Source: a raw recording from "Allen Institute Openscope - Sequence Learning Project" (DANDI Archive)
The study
Head-fixed mice on a running wheel passively watch three 2 s natural movie clips (A, B, C) while two-photon microscopy images four visual cortical areas at two depths each. Training sessions repeat A-B-C for 50 min, then show random order for 20 min; random-order sessions come before and after training.

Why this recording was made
It is one of many, collected to compare activity across areas and learning stages; this excerpt was not chosen for what it shows. Awake mouse 686385 (female, 164 days, Cux2-CreERT2;Camk2a-tTA;Ai93), two earlier A-B-C training sessions on record, 27 min into this session, repeats 270-280 of 500. Primary visual cortex, 275 um deep. GCaMP6f in upper-layer excitatory neurons brightens when a cell fires. Left: fluorescence, fixed contrast. Right: same field as dF/F against each pixel's median in this clip, 0% black to +34% white, so steady brightness is removed; flickering speckle is noise. Pixels 1.2 um; 142 frames over 59.26 s, about 0.42 s each (4 raw frames averaged), so fast events are blurred. Clips run back to back: B from -1.2 s, C 0.8, A 2.8, B 4.8, then the same order every 2 s, with no grey gaps. Mean running speed per 3 s: 29, 33, 12, 3, 4 cm/s, then about 0 from 15 s. Motion-corrected by the authors; smoothed; orientation may be rotated or mirrored.

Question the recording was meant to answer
Do visual cortical neurons come to predict a learned sequence of clips, and is any such prediction shared across areas?

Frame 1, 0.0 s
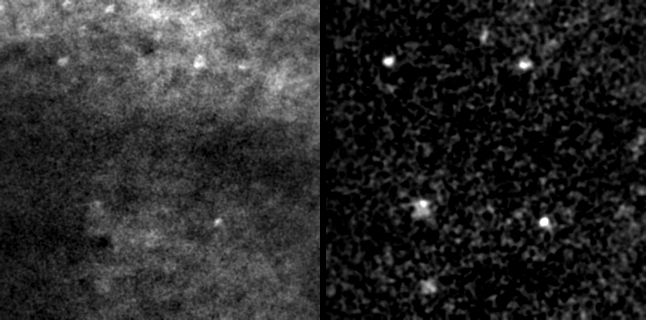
Sparse firing is the state of this patch of primary visual cortex: only about five or six small groups of pixels rise above their own median, while most of the field stays at noise level. The mouse is running at about 29 cm/s and clip B is a little over halfway through.

The cells that can report are upper-layer excitatory neurons. Spikes open their voltage-gated calcium channels, and GCaMP6f brightens as it binds the calcium, then fades over some hundreds of milliseconds. Each neuron combines thalamic and local excitatory input with inhibition and feedback from higher areas, and in mouse V1 running generally raises the gain of visual responses. Strong inhibition and narrow feature tuning usually keep few cells active at once.

Three compact signals are probably somata or thick processes. The broader, dimmer patch around another bright point may be a cell body with its dendrites, or one slightly out of focus. Diffuse fluorescence is mostly neuropil, and the dark band is probably the shadow of a surface vessel, so silence there is weak evidence.

The experiment asks whether repeated A-B-C makes cells anticipate the next clip. One frame cannot separate visual drive, running or prediction; recurrence at the same clip phase, especially after running stops, will be informative.

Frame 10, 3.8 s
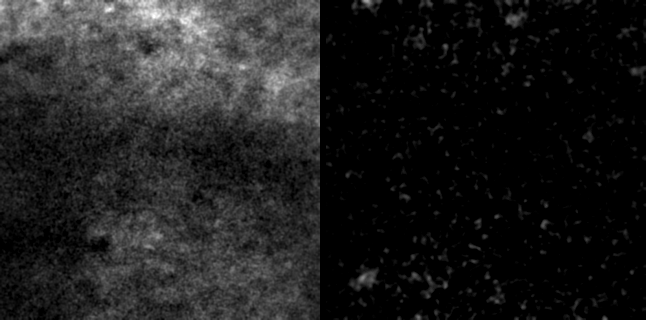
The group active at the start has fallen quiet, and firing has passed to other sparse cells. Most of the compact signals fade within about 0.8 s, as expected when bursts stop, calcium is pumped out and GCaMP6f releases it. One upper cell lingers faintly to 1.3 s, probably because it fired more or later.

One of the original cells fires again at 1.7 s, about halfway through clip C, having been near baseline as C began. A different cell lights up at 2.5 s, late in C, and a broad, weak patch rises during A. This turnover fits neurons tuned to different moments of the movie, but with one pass per clip, spontaneous firing is equally possible.

By 3.8 s most of the field lies below its median although the mouse is still running fast. Reduced neuropil activity could contribute, but so abrupt a dip may also be brain movement out of the imaging plane, so quiet cells here are weak evidence. Nothing yet shows anticipation of B, due at 4.8 s.

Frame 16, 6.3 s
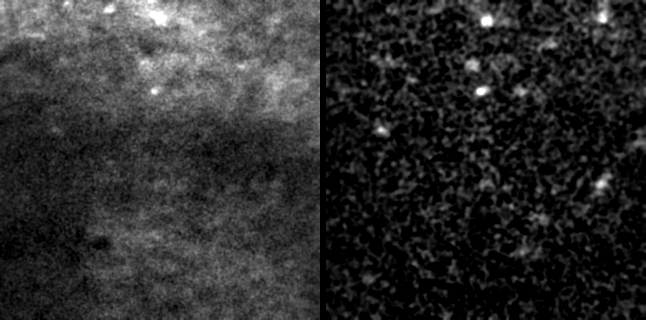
Firing passes rapidly between sparse cells, two of which were already active at the start, then more become active together late in clip B. One lower cell starts at 4.2 s, before B, peaks at 4.6 s with a tapered extension that is probably a dendrite, and is gone by 5.5 s. The upper-left cell seen at 0.0 s jumps back to full signal by 4.6 s and fades until 5.9 s, as expected from a strong burst followed by calcium clearance and GCaMP6f unbinding. Different cells flash near B's onset.

A lower cell right of centre that fired at 0.0 s, 1.2 s into B, fires again at 5.9 s, 1.1 s into the next B. That fits tuning to a mid-B feature, although this mid-B cell also fired in C at 1.7 s.

By 6.3 s about six compact sources are active; one near the top edge and one at the left began by 5.9 s. None of the strong ones was active at 0.0 s, so coactivity here is not a repeated group response. Firing just before B could be prediction, a response to the end of A, or spontaneous activity.

The whole field also brightens. Neuropil input may have risen; dark landmarks stay in place and blur only slightly, so a shift in depth as the mouse slows could add to the rise.

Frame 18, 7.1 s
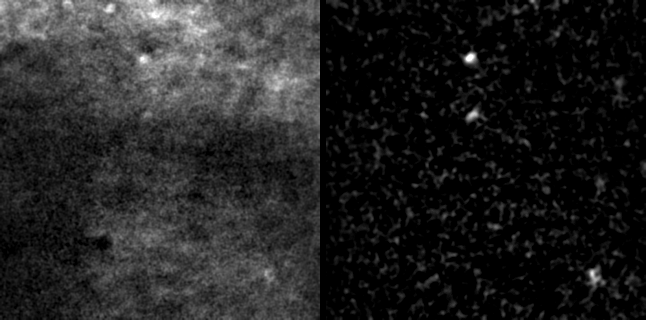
The active set is replaced again as clip B gives way to C. Four of the late-B cells are back at noise by 6.7 s, or nearly so, and the lower right-hand one lingers faintly to 7.1 s. The brightest falls to under a third of its signal within 0.42 s, as expected when a burst ends, calcium is cleared and GCaMP6f releases it. The field-wide brightening vanishes in the same step, so a shared drive may have ended; a small shift in depth could exaggerate both changes.

One upper cell does the opposite, climbing from moderate at 6.3 s to its strongest at 7.1 s despite the dimming, so it probably kept firing and accumulating calcium across the clip boundary. Its rise began before C, so C cannot have started it. Late-B drive, anticipation or spontaneous firing all remain possible.

A pair of sources near the right edge flashes at 6.7 s and fades. By 7.1 s, about 0.3 s into C, an elongated source, perhaps a soma with a dendrite, and a lower cell appear. That delay allows a visual response to C's onset, but one pass cannot establish it.

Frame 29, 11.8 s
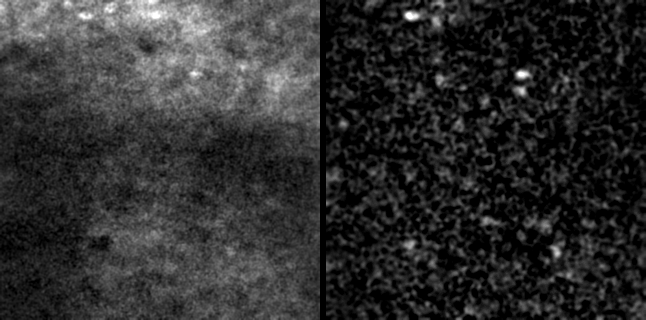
Firing keeps moving between sparse cells as running falls to about 3 cm/s, so locomotion is not needed for this turnover. All the early-C sources are at or near noise by 8.0 s, when a cell at the upper left and another at the right edge are strongly active; both are quiet by 8.8 s. A mid-field cell then fires around A's onset and is weak by 9.7 s. It fires again, more strongly, at 10.5 s, late in A, so these are separate bouts and B, due at 10.8 s, probably did not start the second.

A top cell that was weak at 8.8 s, entering A, is strong at 11.8 s, halfway through B. Its neighbour rises weakly at 10.5 s and is strongest from 10.9 to 11.3 s, too close to B's onset for B to be the likely cause; late-A drive, anticipation or spontaneous firing could explain it.

By 11.8 s two adjacent sources, probably neighbouring cells or a soma and process, are active. The mid-B cell of 0.0 and 5.9 s is faintly active at nearly the same phase. Weak signal rises field-wide from 11.3 s; neuropil input or a focus shift could cause that rise.

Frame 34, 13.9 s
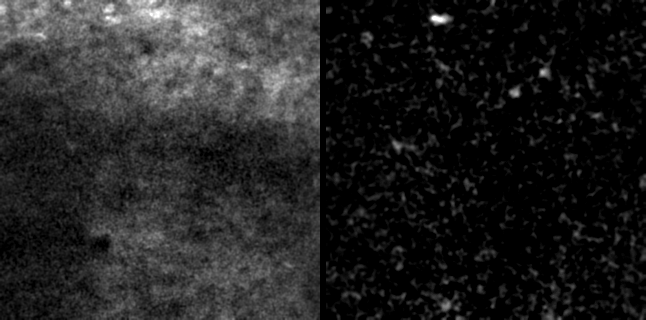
Firing stays sparse and moves to new cells as B gives way to C, with the mouse barely moving. The strong top cell and the brighter of the adjacent pair drop to noise by 12.2 s, while another source flares at the top edge. A compact lower cell then fires at 12.6 s, late in B. It fades through 13.0 s and is gone by 13.4 s, as expected from a short burst and GCaMP6f decay. Because it fired before C began at 12.8 s, C cannot have started it; late-B features, anticipation or spontaneous firing could. The same cell fired late in C at 2.5 s, so it is not confined to B.

The diffuse signal is high at 12.2 s and falls by 12.6 s, nearly the same clip phase as the rise at 6.3 s. B-driven neuropil input would explain this repeat, but two passes do not exclude movement. The group of compact sources seen at 6.3 s does not reappear.

Midway through C, at 13.9 s, a top source fires strongly. It lies at the site of the neighbour active near 10.9 s, so that cell's firing is not confined to one clip.

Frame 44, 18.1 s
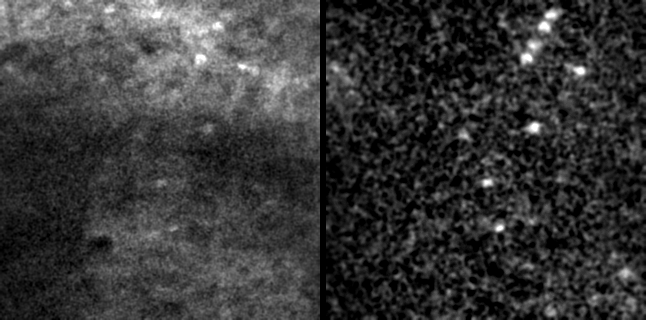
Late in clip B, a cluster of neurons becomes active after several seconds of sparse turnover. No more than about four strong sources are active at any one moment until 17.7 s, and about eight are by 18.1 s. Four of these lie in a line and could be neighbouring somata or bright stretches of one process, and another sits at the upper margin of the vessel-shadow band. None of the strong ones was active at 6.3 s, so the same group has not returned.

Diffuse signal rises with them at nearly the clip phase of 6.3 and 12.2 s, almost twice as far, now while the mouse is stationary. This favours B-driven neuropil input, and running-related brain movement can no longer explain every rise, though arousal or smaller shifts still could.

The top cell stays bright to 14.7 s, climbs again from 16.4 s, just before B, and lasts to 17.7 s. It is the cell active at 10.9 s, so it has fired across the A-to-B change on two successive passes. That fits late-A drive or anticipation, but its mid-C firing leaves chance open. An upper right cell fires at 14.3 s, 1.5 s into C, and again late in A at 16.4 s. The mid-B cell is weakly active at 17.7 s, 0.9 s into B.

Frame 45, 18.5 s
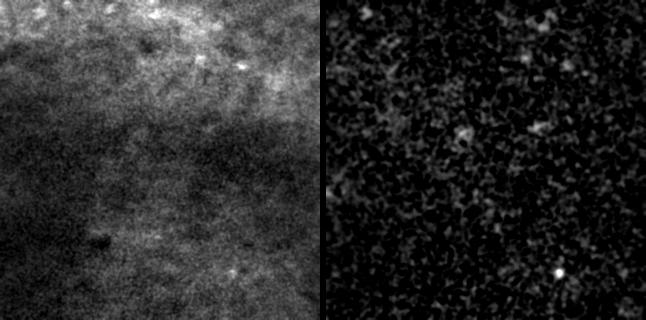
The late-B cluster shuts down almost as quickly as it formed, before C starts at 18.8 s, so C's onset cannot have ended it. By 18.5 s the line of four has lost most of its signal, two lower cells are at noise, and the cell at the vessel-shadow margin leaves only a faint trace. A shared volley that stopped abruptly, followed by calcium clearance and GCaMP6f unbinding, could explain this. Landmarks stay in register and keep their usual pattern, so a focus shift gains no support here.

A lower cell does the opposite, rising from noise to strong signal in one step about 0.3 s before C. It is the cell that fired at 12.6 s, at nearly the same point late in B. Two successive passes favour drive by a late-B feature, though anticipation of C fits equally well. A weak ring-like source persists mid-field, perhaps a soma with dim indicator in its nucleus.

Diffuse signal falls too, near the phase of the drops at 6.7 and 12.6 s. This third pass strengthens the case for clip-locked neuropil input, without showing prediction.

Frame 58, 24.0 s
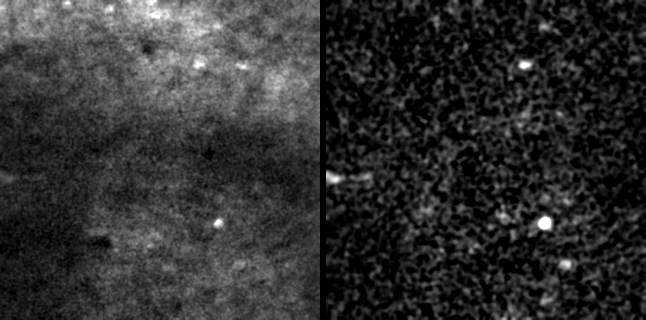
Firing drops low as C begins, recovers, and then gathers into a second burst of coactivity in late A. The late-B cell is nearly at noise by 19.3 s. By 20.2 s a neighbouring pair, the upper right cell and a mid-field cell are strong, and by 22.3 s about six compact sources are, so clusters are not special to late B. The upper right cell has now fired 1.3 to 1.5 s into two successive C passes, and late in two A passes.

Most of these sources are gone by 23.1 s, 0.3 s into B, as the field dims. The upper right cell and the top cell are both saturated at 22.7 s and still bright at 23.1 s, so they probably began firing before B. This top cell is the one seen at 10.9 and 16.8 s, making three successive passes across the A-to-B change. A late-A feature or anticipation of B would fit.

By 24.0 s diffuse signal rises again, a fourth pass near this B phase. The mid-B cell fires hard 1.1 s into B, joined by an upper cell last bright at 0.0 s at the same phase; both favour tuning to B. A left-edge source, also active in C and A, now shows a thin extension, probably a dendrite.

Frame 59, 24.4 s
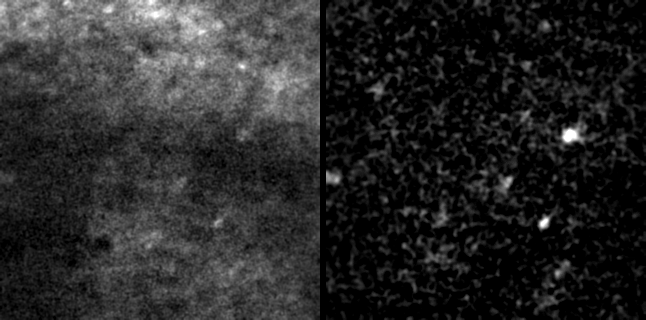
Firing passes to a new neuron late in B while most of the active group fades. A cell at the right of mid-field, in the dim band thought to lie under a vessel, climbs from noise to strong signal within 0.4 s. Its raw fluorescence stays modest because its baseline is low, so strong bursts can still be detected there. It fires before C starts at 24.8 s; late-B drive, anticipation or spontaneous firing could explain it. The late-B cell of 12.6 and 18.5 s begins to rise as well.

The mid-B cell that fired hard at 24.0 s has fallen to under half its signal and looks narrower, with a faint process, probably a dendrite. The upper cell that fired with it drops to about a third, and the left-edge extension disappears. Calcium clearance and GCaMP6f unbinding after short bursts are enough to explain losses of this size; a small focus shift could add to the change in shape.

Diffuse signal drops again before C, a fourth pass near this phase. That supports clip-locked neuropil input, though focus shifts remain a competing cause.

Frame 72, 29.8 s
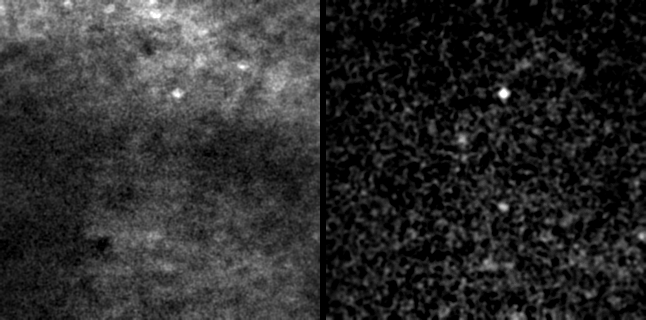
Firing falls back to about one strong cell at a time through C, regroups briefly late in A, and almost stops as B begins. The late-B cell is strong at 24.8 s, as B gives way to C, its third successive pass near this phase. It and the other late-B sources are nearly at noise by 25.2 s, consistent with calcium clearance and GCaMP6f unbinding. A different lower cell is bright from 25.6 to 26.5 s, mid-C. An upper-left cell saturates only 0.1 s into A, probably too soon for A to have driven it; late-C features, anticipation or spontaneous firing could. A lower-left cell fires at 28.2 s, late in A. Three others follow at 28.6 s, among them the mid-field cell that fired at 10.5 s, at the same late-A phase.

At 29.0 s, 0.2 s into B, no compact source stands out and most of the field is below its median. The top cell that crossed the three previous B onsets is silent, which weakens the case for anticipation.

By 29.8 s an upper cell fires strongly, with weaker sources below it. Diffuse signal rises again mid-B, a fifth pass with the mouse stationary on the last three, favouring clip-locked neuropil input even when few somata are active.

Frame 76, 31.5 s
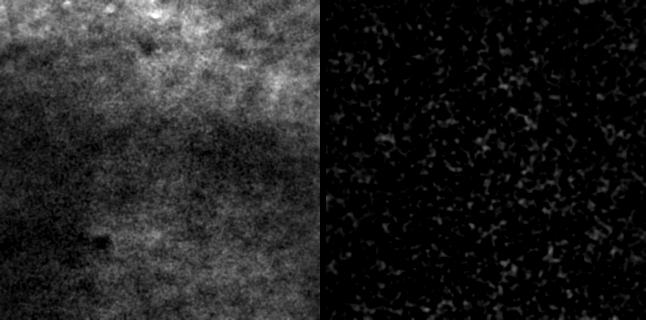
Firing drains away through late B, and this patch is almost silent 0.7 s into C. The strong upper cell is faint by 30.3 s and at noise by 30.7 s, so its burst was probably brief, followed by calcium clearance and GCaMP6f unbinding. Another source near the top appears weakly at 30.7 s, just before C, and is lost by 31.5 s. The right-edge source lasts until about 31.1 s, so activity declines cell by cell rather than all at once.

Diffuse signal falls before C on a fifth pass, again favouring clip-locked neuropil input. It sinks further after C starts at 30.8 s, with no obvious sideways jump of the landmarks. Lower shared drive or stronger inhibition could explain this quiet; a small depth shift could deepen it.

No strong group answers C's onset. The two sources seen 0.3 s into C at 7.1 s do not clearly return, which weakens the case that C's onset drove them reliably.

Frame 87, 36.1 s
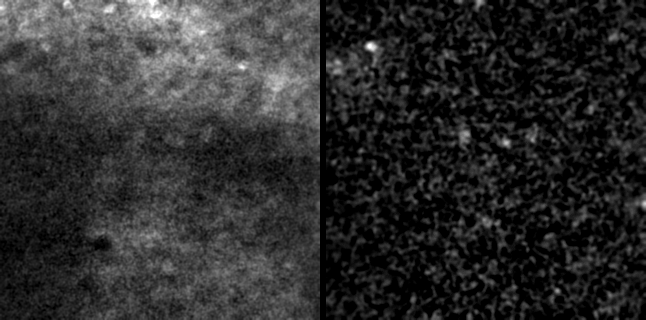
The patch emerges from its near-silence one cell at a time, then becomes broadly active again in clip B. The upper right cell fires strongly at 32.4 s, 1.6 s into C, and is back to noise by 32.8 s. It fired at nearly the same C phase at 14.3 and 20.2 s and faintly at 26.5 s, so four successive passes favour tuning to a late-C feature, although it has fired late in A as well. A different upper cell is bright 0.4 s into A, late enough for A to have driven it, and is faint by 33.6 s, suggesting a brief burst. Only the mid-field cell follows, weakly at 34.5 s, late in A as at 10.5 and 28.6 s.

At 35.3 s, 0.5 s into B, no compact source stands out. The top cell leaves no trace for a second pass, again weakening the case for anticipation.

By 36.1 s an upper-left cell and a right-edge source are strong, with weaker mid-field sources. Diffuse signal rises at this B phase on a sixth pass, so clip-locked neuropil input gains support, though recurring small focus shifts are not excluded.

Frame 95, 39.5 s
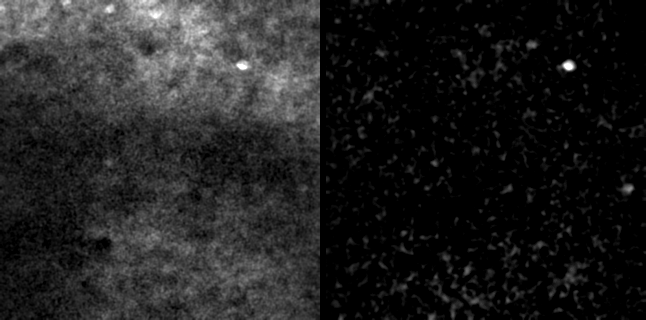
Firing passes from the late-B group to a new sequence of cells, ending in the upper right neuron firing hard across the change from C to A. The late-B cell is active at 36.6 s, just before C, its fourth B pass near this phase, after missing the previous one. The upper-left cell and mid-field sources weaken before C begins at 36.8 s and are lost by 37.4 s, while diffuse signal falls on a sixth pass, again favouring clip-locked neuropil input.

A top cell then flashes at 37.8 s. A lower cell is bright at 37.4 s and from 38.2 to 38.7 s but nearly absent at 37.8 s, so it either fired in two bouts or briefly left the imaging plane.

A neighbour of the upper right neuron leads, then fades as that neuron rises at 38.2 s. It saturates the display by 39.1 s, so it probably kept firing and accumulating calcium. It is the cell that fired at this C phase at 14.3, 20.2 and 32.4 s, so tuning to a late-C feature gains support, and A cannot have started it. It stays bright at 39.5 s while most of the field dims.

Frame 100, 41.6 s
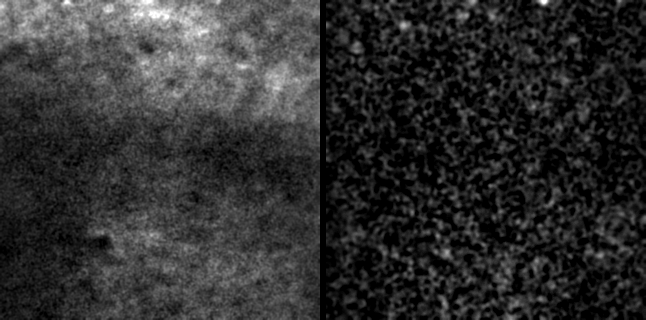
Firing hands over from the upper right neuron to a brief group of cells around B's onset, then almost stops before diffuse signal rises. The upper right neuron loses signal step by step, is moderate at 39.9 s and near baseline by 40.3 s, as calcium clearance and GCaMP6f unbinding would produce after a burst that ended early in A. A source at the top right corner flashes at 39.9 s.

A top source, a mid-field cell and an upper-left cell appear weakly at 40.3 s and are stronger at 40.8 s, joined by a right-hand cell with a dim surround, perhaps dendrite. The first three began before B, so late-A drive, anticipation or spontaneous firing remain possible. The upper-left cell also fired late in A at 28.6 s.

All are nearly lost by 41.2 s, repeating the early-B quiet of the previous two passes. By 41.6 s diffuse signal rises for a seventh time, with only a top-edge source strong. Light leaking from the stimulus screen would also be clip-locked, but the same frames have produced rises differing almost twofold, and the rises are larger where tissue is brighter, so screen light is unlikely to explain them alone.

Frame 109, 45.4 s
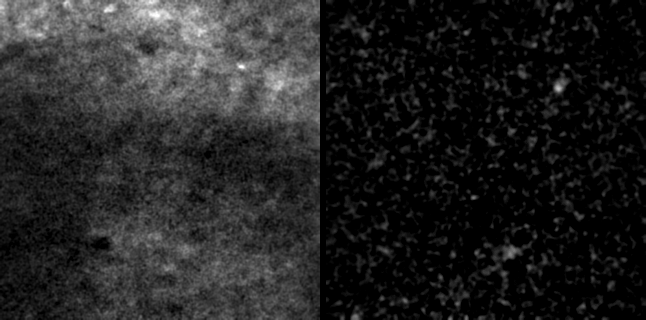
Firing stays sparse and passes through brief groups as B gives way to C and then A. At 42.0 s, 1.2 s into B, a cell at the margin of the vessel-shadow band and a lower right cell are strong, and diffuse signal is at its height. The margin cell is the one in the late-B cluster at 18.1 s, at the same B phase, which fits tuning to B. By 42.9 s both are at noise and the diffuse signal has dropped, a seventh late-B fall.

A top cell takes over at 42.9 s with an upper source and remains bright at 43.7 s. Strong signal only 0.1 s into C suggests late-B drive, anticipation or chance. Diffuse signal then climbs from 44.1 s to a second high at 45.0 s, as high as some B peaks though few compact cells are active, so such rises are not unique to B.

The upper right neuron fires at 44.6 s, 1.7 s into C, its fifth clear C pass, further supporting late-C tuning. At 45.0 s an upper-left cell is strong 0.1 s into A, exactly where it fired at 26.9 s. A neighbour of the upper right neuron, already faint at 44.1 s, is active at 45.0 and 45.4 s, so A did not start it. Most of the field is then dim.

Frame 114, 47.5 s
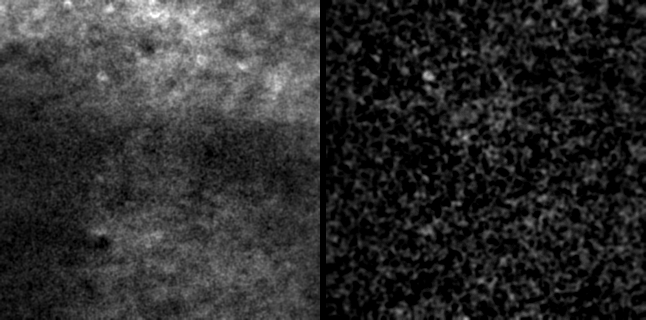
Sparse firing builds through A, collapses as B begins, then gives way to an eighth rise in diffuse signal. An upper cell with a hazy surround, perhaps dendrites or neuropil, flashes at 45.8 s. A mid-field cell strengthens into 46.2 s, when the source at the top right corner, already rising at 45.8 s, reaches saturation. That source also flashed about 1.1 s into A at 16.0 and 39.9 s, so an A feature may drive it. It is weaker by 46.7 s, before B starts at 46.8 s. The upper-left cell that fired late in A at 28.6 and 40.8 s fires at 46.7 s, again late in A. The upper right neighbour is bright at 45.4 s, nearly lost at 45.8 s and back at 46.2 s, fitting two bouts or unstable focus.

At 47.1 s, 0.3 s into B, the patch is nearly silent, as on the previous three passes. By 47.5 s an upper-left cell fires and diffuse signal rises across the field. Clip-locked neuropil input fits; landmarks keep their usual pattern, so a focus shift gains no support.

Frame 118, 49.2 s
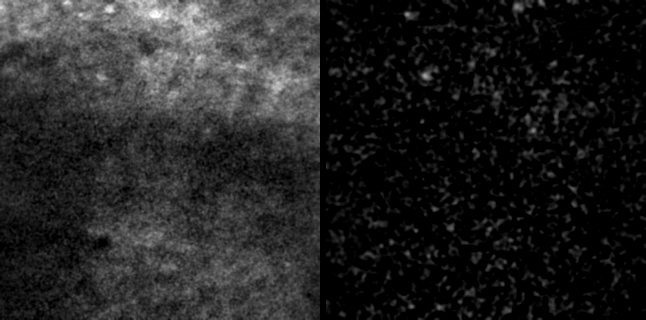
One neuron dominates clip B, then the patch quietens as C begins. The cell at the upper margin of the vessel-shadow band goes from noise to saturation between 47.5 and 47.9 s, 1.1 s into B. It is still saturated at 48.3 s and brightens clearly in raw fluorescence, so strong repeated spiking is likely. It is the cell that fired at 18.1 and 42.0 s, each time 1.1 to 1.3 s into B. That favours tuning to a mid-B feature, with a strength that varies between passes, rather than anticipation of C.

Two right-edge sources flash at 47.9 s and fade by 48.3 s. The upper-left cell is lost at 48.3 s but faintly back by 49.2 s, fitting separate bouts or unstable focus.

The dominant cell is weak by 48.8 s, when diffuse signal makes its eighth fall near the B–C boundary, as clip-locked neuropil input would. No strong group answers C's onset; only weak top sources appear.

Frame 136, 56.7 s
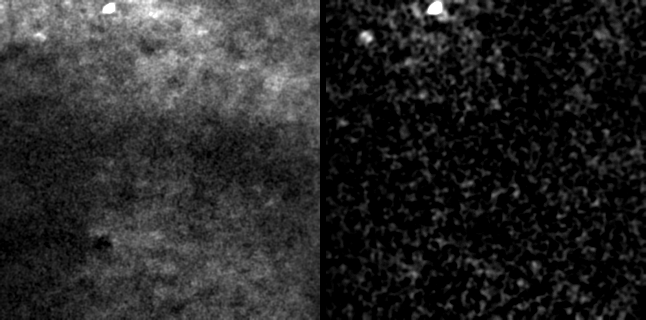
Several neurons return near the same clip phase as before, good evidence for clip tuning. An upper-left cell, strong at 50.4 s late in C, stays bright until 51.3 s, 0.4 s into A, and fires again at 56.7 s, late in C. It also fired at A's onset at 26.9 and 45.0 s, so a feature near the C-to-A change or anticipation of A would both fit. Another upper-left cell fires at 52.5 s, late in A, as on several earlier passes.

The shadow-margin cell is active from 53.8 s and saturates at 54.2 s, 1.4 s into B, its fourth B pass. The upper-left cell that joined it in the previous B fires with it again. Yet the diffuse rise is weak this time, less than half any earlier one, so it is not fixed by the clip frames alone.

A is quiet at 51.7 s, and no compact source stands out at 53.0 s, the fifth successive lull just after B's onset. At 55.1 s, 0.2 s into C, several cells are strong at once, including the top cell active at C's onset at 42.9 s. The late-C upper right neuron is silent in both C passes.

At 56.7 s, 0.1 s before A, a top-edge cell, distinct from the earlier A-to-B top cell, saturates and brightens in raw fluorescence, implying strong spiking that A cannot have started.

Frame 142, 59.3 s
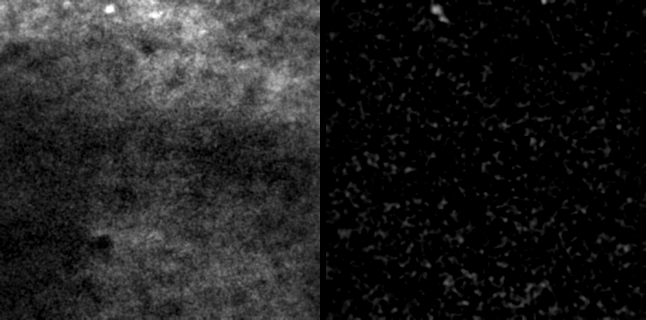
One top neuron keeps firing through almost all of clip A while its neighbours fire only in short turns. It stays saturated from 56.7 to 58.4 s, far longer than GCaMP6f takes to fade after a single burst, so repeated spiking probably kept its calcium high. It weakens at 58.8 s, as B begins, and is faint at 59.3 s with a tapered extension, perhaps dendrite. This site was quiet on every earlier A pass, so reliable A tuning or anticipation of A is unlikely; a spontaneous or state-dependent bout fits.

The upper-left late-C cell lasts until 57.2 s, when several lower sources appear; most are lost by 57.6 s. A right-edge cell then flashes once. The top right corner source is active at 58.0 s, again about 1.1 s into A, supporting its A tuning, and a left cell fires at 58.4 s, fading before B.

At 59.3 s, 0.5 s into B, only the top cell's remnant stands out: a sixth lull near B's onset. The field is even dimmer at 57.6 s, so such lulls are not unique to B. Recurring lulls do not establish prediction.

